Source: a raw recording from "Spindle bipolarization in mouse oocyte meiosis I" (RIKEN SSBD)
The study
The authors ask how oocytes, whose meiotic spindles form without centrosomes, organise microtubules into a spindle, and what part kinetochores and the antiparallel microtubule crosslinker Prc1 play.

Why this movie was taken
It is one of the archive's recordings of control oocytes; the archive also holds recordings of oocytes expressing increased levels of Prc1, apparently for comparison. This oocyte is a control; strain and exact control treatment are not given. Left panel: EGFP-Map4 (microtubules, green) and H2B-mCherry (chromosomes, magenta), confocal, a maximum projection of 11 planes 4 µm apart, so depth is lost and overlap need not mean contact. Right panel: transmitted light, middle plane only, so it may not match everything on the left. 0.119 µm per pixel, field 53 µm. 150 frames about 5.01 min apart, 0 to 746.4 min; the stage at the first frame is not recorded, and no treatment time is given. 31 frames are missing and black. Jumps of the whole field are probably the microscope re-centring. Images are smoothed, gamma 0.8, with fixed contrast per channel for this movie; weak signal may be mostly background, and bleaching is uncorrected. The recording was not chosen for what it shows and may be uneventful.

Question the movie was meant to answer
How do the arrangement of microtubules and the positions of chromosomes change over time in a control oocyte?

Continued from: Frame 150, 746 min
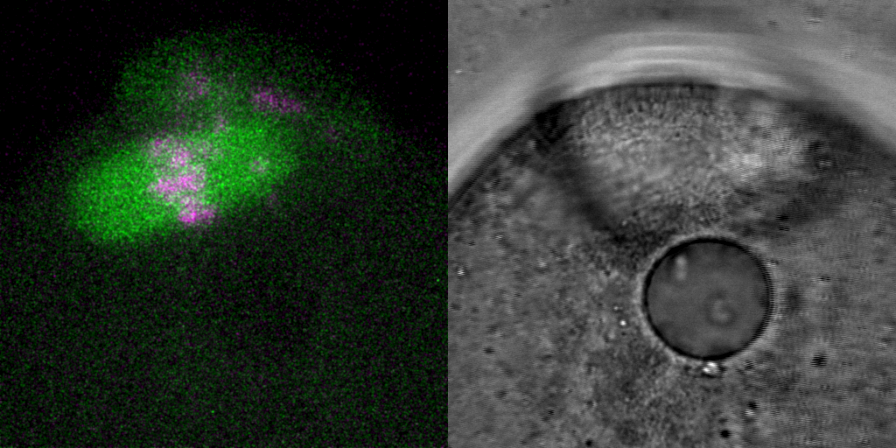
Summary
The oocyte builds spindles without centrosomes by growing microtubules near its chromosomes and, probably, sorting antiparallel ones into opposed arrays. It began with an intact nucleus. By 25 min Map4-labelled microtubules extended among the chromosomes, and by 40 min they had merged into one mass. An apolar ball with chromosomes over its surface persisted until about 205 min. Chromosomes shifted to opposite flanks by 240 min, the mass was clearly elongated by 255 min, and by 301 min every visible chromosome had reached an equatorial band. The spindle drifted off-centre from about 326 min, faster after 366, and lay about 2 µm beneath the cortex by 416 min with one chromosome still off the plate. Homologues were about 25 µm apart, and the polar body bulging, by 426 min; it was largely cut off by 491 min. No nucleus re-formed. A second spindle stood around the retained chromosomes by 536 min and held a plate by 606 min. It stayed about 28 µm long, without anaphase, to 746 min, which fits metaphase II arrest. Forces, attachments and cell-cycle regulators are inferred from other work.

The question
The movie answers the descriptive question clearly for this one oocyte. Microtubules went from perinuclear patches (0 min) to an apolar ball (80–205), an elongating oval (230–271) and a tapered bipolar spindle (336–366), which was then replaced by a second (506–536). Chromosomes went from around the nucleolus to the ball's surface, the flanks and the equator, then separated (by 426) and realigned (606).

It answers the mechanism only in part. Symmetry breaking preceded full congression, but neither kinetochores nor Prc1 is labelled or perturbed, so their roles remain untested here. The archive's one oocyte with increased Prc1 is suggestive: its nucleus had gone by 40 min, its Map4 was already elongated by 55 min without a long ball phase, and it showed no anaphase by 736 min. One cell of each kind cannot establish the cause. Projection and missing frames limit depth, timing and judgement of late alignment.

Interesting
1. *Fast second spindle.* An elongated spindle emerged over about 30 min (506–536), whereas the first spent nearly three hours as a ball. Surviving polymer or persistently high Cdk1 activity might supply an axis. The contrast is clear; the cause is a guess. Test: photoconvert first-spindle tubulin, or depolymerise microtubules after anaphase I and time the regrowth.

2. *No polar-body plate.* The polar body held an elongated Map4 mass about 26 by 12 µm at 556 min, but by 571 min it looked rounded and it later dimmed, while its chromosomes stayed scattered to 746 min as the oocyte's aligned. The polar body may lack organising centres or assembly factors, or its spindle may fail to hold. Confidence is moderate, because depth is lost and the polar body moved. Test: finer optical sections with labelled pericentrin and a Cdk1 sensor.

3. *Unsettled meiosis II alignment.* Chromosomes left and rejoined the plate (621–666, 681–746) while spindle length held, first toward one pole (621–651), later toward either. A faint body over the other half-spindle at 746 min had been there for over 90 min and probably belongs to the polar body. Attachment correction is plausible, but rocking or polar-body overlap could contribute. Test: track labelled kinetochores in 3D, with and without Aurora kinase inhibition.

